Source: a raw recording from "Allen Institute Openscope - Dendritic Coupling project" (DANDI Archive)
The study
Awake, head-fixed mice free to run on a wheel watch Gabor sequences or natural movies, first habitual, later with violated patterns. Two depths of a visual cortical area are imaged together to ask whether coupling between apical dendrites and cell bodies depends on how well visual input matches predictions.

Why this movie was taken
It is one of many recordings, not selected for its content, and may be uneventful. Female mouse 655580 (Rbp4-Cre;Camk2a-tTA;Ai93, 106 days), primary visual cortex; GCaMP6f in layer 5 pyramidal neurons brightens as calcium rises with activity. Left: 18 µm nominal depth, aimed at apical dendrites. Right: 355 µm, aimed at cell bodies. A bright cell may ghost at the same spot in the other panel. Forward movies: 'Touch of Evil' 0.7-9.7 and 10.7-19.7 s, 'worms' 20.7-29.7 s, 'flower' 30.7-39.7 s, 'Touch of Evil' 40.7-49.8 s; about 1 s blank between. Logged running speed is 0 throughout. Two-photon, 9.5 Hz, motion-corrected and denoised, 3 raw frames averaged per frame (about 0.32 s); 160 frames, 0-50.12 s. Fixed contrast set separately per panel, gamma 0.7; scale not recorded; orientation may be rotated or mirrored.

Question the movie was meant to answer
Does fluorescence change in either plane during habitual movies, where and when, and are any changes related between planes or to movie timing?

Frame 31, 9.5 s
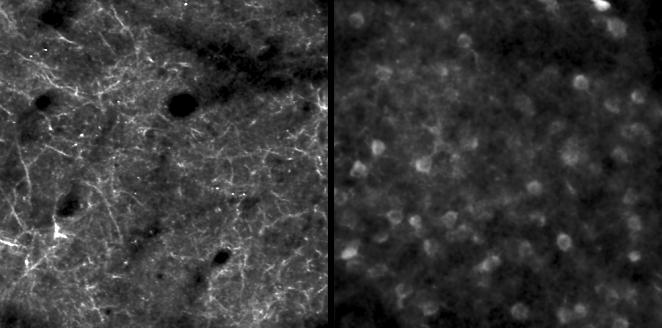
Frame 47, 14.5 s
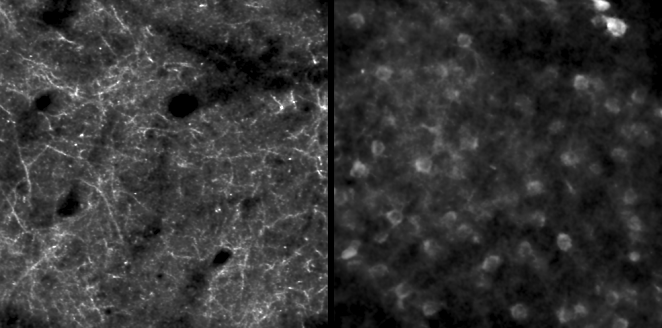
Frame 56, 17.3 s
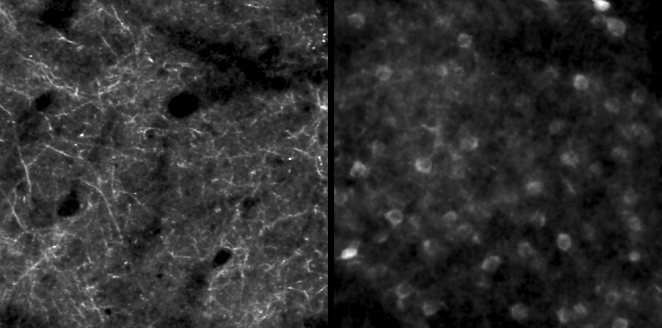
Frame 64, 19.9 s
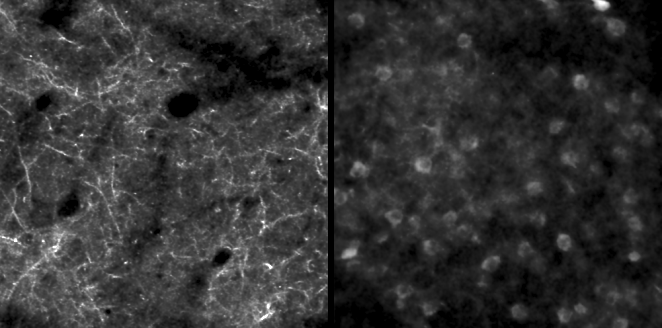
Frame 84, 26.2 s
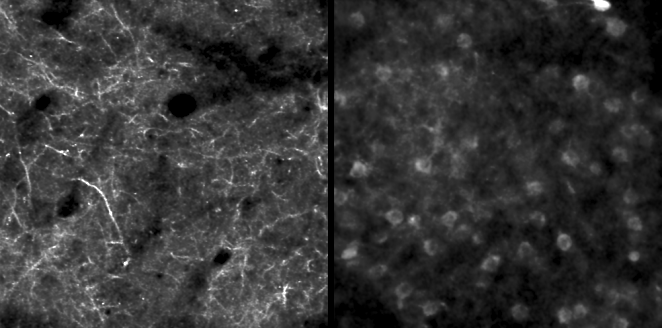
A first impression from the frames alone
One compact layer 5 profile becomes active 7-8 s into all five films, whatever the images. Seen: it is raised or bright near 8.5, 18.6, 28.7, 38.5 and 48 s while most neighbours stay steady. Three different films produce this timing, so one film's images cannot be the sole cause. Inference: the cell may follow elapsed time since onset in a habituated 10 s schedule (an expectation-like signal), or a slow arousal, respiratory or network rhythm of similar period. Amplitude varies strongly (large at 8.5, 38.5 and 48 s, weak at 18.6 and 28.7 s), and it was also weakly active at 26.2 s. A temporal-expectation cell would bear directly on the prediction question.

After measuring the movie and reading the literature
One visual-cortex cell peaks late in five films
In one 50-second recording of a mouse's visual cortex, 1 of 168 examined spots was brightest 7 to 8 seconds into all five film showings (three different films), but its likely match three days later did not keep that timing, so it is not shown to be a clock or expectation cell.

The tests that decide between causes could not be run: there is no film-free epoch of this cell, no change of film length, and no pupil or face signal. The one repeat that could be tested came out against a fixed timer.

Seen: layer 5 cells here are mostly quiet, with brief calcium rises. One of 168 deep-plane profiles has its largest rise late in 5 of 5 films: 7.8, 7.9, 8.0, 7.8 and 7.2 s after onset of 'Touch of Evil' (three times), 'worms' and 'flower', at 16 to 58 times frame noise. The first reader's times, unequal sizes and extra event at 26.2 s are correct; another smaller event is at 46.7 s. Shifts are at most 0.1 px, neighbours fire at other times, and no ghost appears above it. Frame averaging and denoising could smear events slightly, not create one per film. The excerpt is 480 of 37,455 raw frames, so luck of the excerpt remains.

How surprising is it? Against independent shifts, taking the best of 168 profiles, p = 0.014, and no single film carries it. But four films give 0.056, five movies searched make it about 0.07, and shuffling gaps between its events gives 0.045 for the already chosen cell.

Three days later the neighbouring cells match (r = 0.82). The matched spot is active but unaligned (p about 0.3), with events at 7-8 s in 2 of 5 films and none in forward 'Touch of Evil'. Its identity is inferred, the plane is nominally 10 um off, and that session had reversed films.

In a second mouse one cell peaked at 7.9, 8.75, 8.25 and 8.0 s in four films (corrected p = 0.022). It fails the stricter count, and its first peak coincides with running onset. Three other film movies had no such cell.

At 8.3 and 38.3 s, in different films, several profiles in both planes fired with the target, but the population patterns of its other events do not match.

Inferred: chance plus state events is likeliest (45%), then film-driven episodes of variable gain (25%), elapsed time or anticipation (15%), and an intrinsic rhythm (12%). The nearest paper, PMC8397750, reports sparse gain-variable episodes to one repeated film in layer 2/3; PMC13496207 reports elapsed-time signals over 0.5-2.5 s there. What is left as new is film-invariant late timing in one layer 5 cell, not found in eight searches and not explained.

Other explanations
1) Film-driven episodes with variable gain, three films happening to drive the cell late (about 25%). For: such episodes are published for V1 watching 'Touch of Evil' (PMC8397750). Against: coincidence in three films; no 7-8 s response at the matched spot to forward 'Touch of Evil', though drift and a nominal 10 um depth difference weaken this. Test needed: many repeats per film; not possible here.
2) Time since onset or anticipation of film end (about 15%). For: three films share the timing; the rec_15983630 cell peaks at 7.9-8.75 s in four films. Against: not kept at the matched spot; none in three other film movies; the second cell's first peak coincides with running onset. Test needed: change film or blank length; not possible here.
3) Intrinsic rhythm near 10 s (about 12%). For: intervals 9.5-10.2 s. Against: no global signal of this period, irregular at the matched spot. Test needed: a film-free epoch of the same cell; not available.
4) Motion, focus, crosstalk, display or averaging artefact (about 3%). Shift at most 0.1 px, steady neighbours, no superficial ghost. Averaging 3 raw frames and the authors' denoising can smear an event by fractions of a second but cannot place events every film; shrinking does not affect timing. Excerpting is the real risk: the clip is 480 of 37,455 raw frames, so five films may be unrepresentative (this belongs to the chance explanation).

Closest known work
PMC8397750 (opened), the nearest: mouse V1 layer 2/3, repeated 30 s 'Touch of Evil'; sparse episodes precise in time, gain varying across weeks. Same: sparse, timed, variable gain. Differs: one film, layer 2/3. Left as new: alignment across different films in one layer 5 cell, in one 50 s clip.
PMC13496207 (opened): passive mice, layer 2/3 visual and parietal cortex; ramps and elapsed-time coding over 0.5-2.5 s from stimulus-evoked dynamics rather than prediction, also in naive mice. Differs: blank intervals, short times; states that layer 5 is not covered.
PMC10849505 (opened): layer 2/3 V1 sequence learning; raised activity when an expected element is omitted. Differs: short sequences, layer 2/3.
PMC8397766 (not opened, abstract only): responses to natural movies drift across sessions, a possible reason for the lost timing.

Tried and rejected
Superficial partner: the best superficial correlation (0.76) ranks 2 of 160 shifts, so something there co-varies, but spots inspected at (147,118), (49,47) and (139,279) fire in only one or two films; none is shown to be this cell's dendrite. Same cell in rec_15984808: ROI (208,66) near the predicted spot, p = 0.002 uncorrected but 0.16 corrected, is a faint slow drift without a compact cell. Bright bands as cause of the late cell in rec_15983630: dropping 10 band frames left the peaks, p = 0.0036 uncorrected. That cell's first peak (8.7 s) coincides with running onset and rising mean brightness, and it fails the stricter count, so it is weak support. One ensemble behind all five events: population patterns match only between films 1 and 4 (r = 0.66; other pairs -0.14 to 0.19); (90,23) alone follows four of five events.

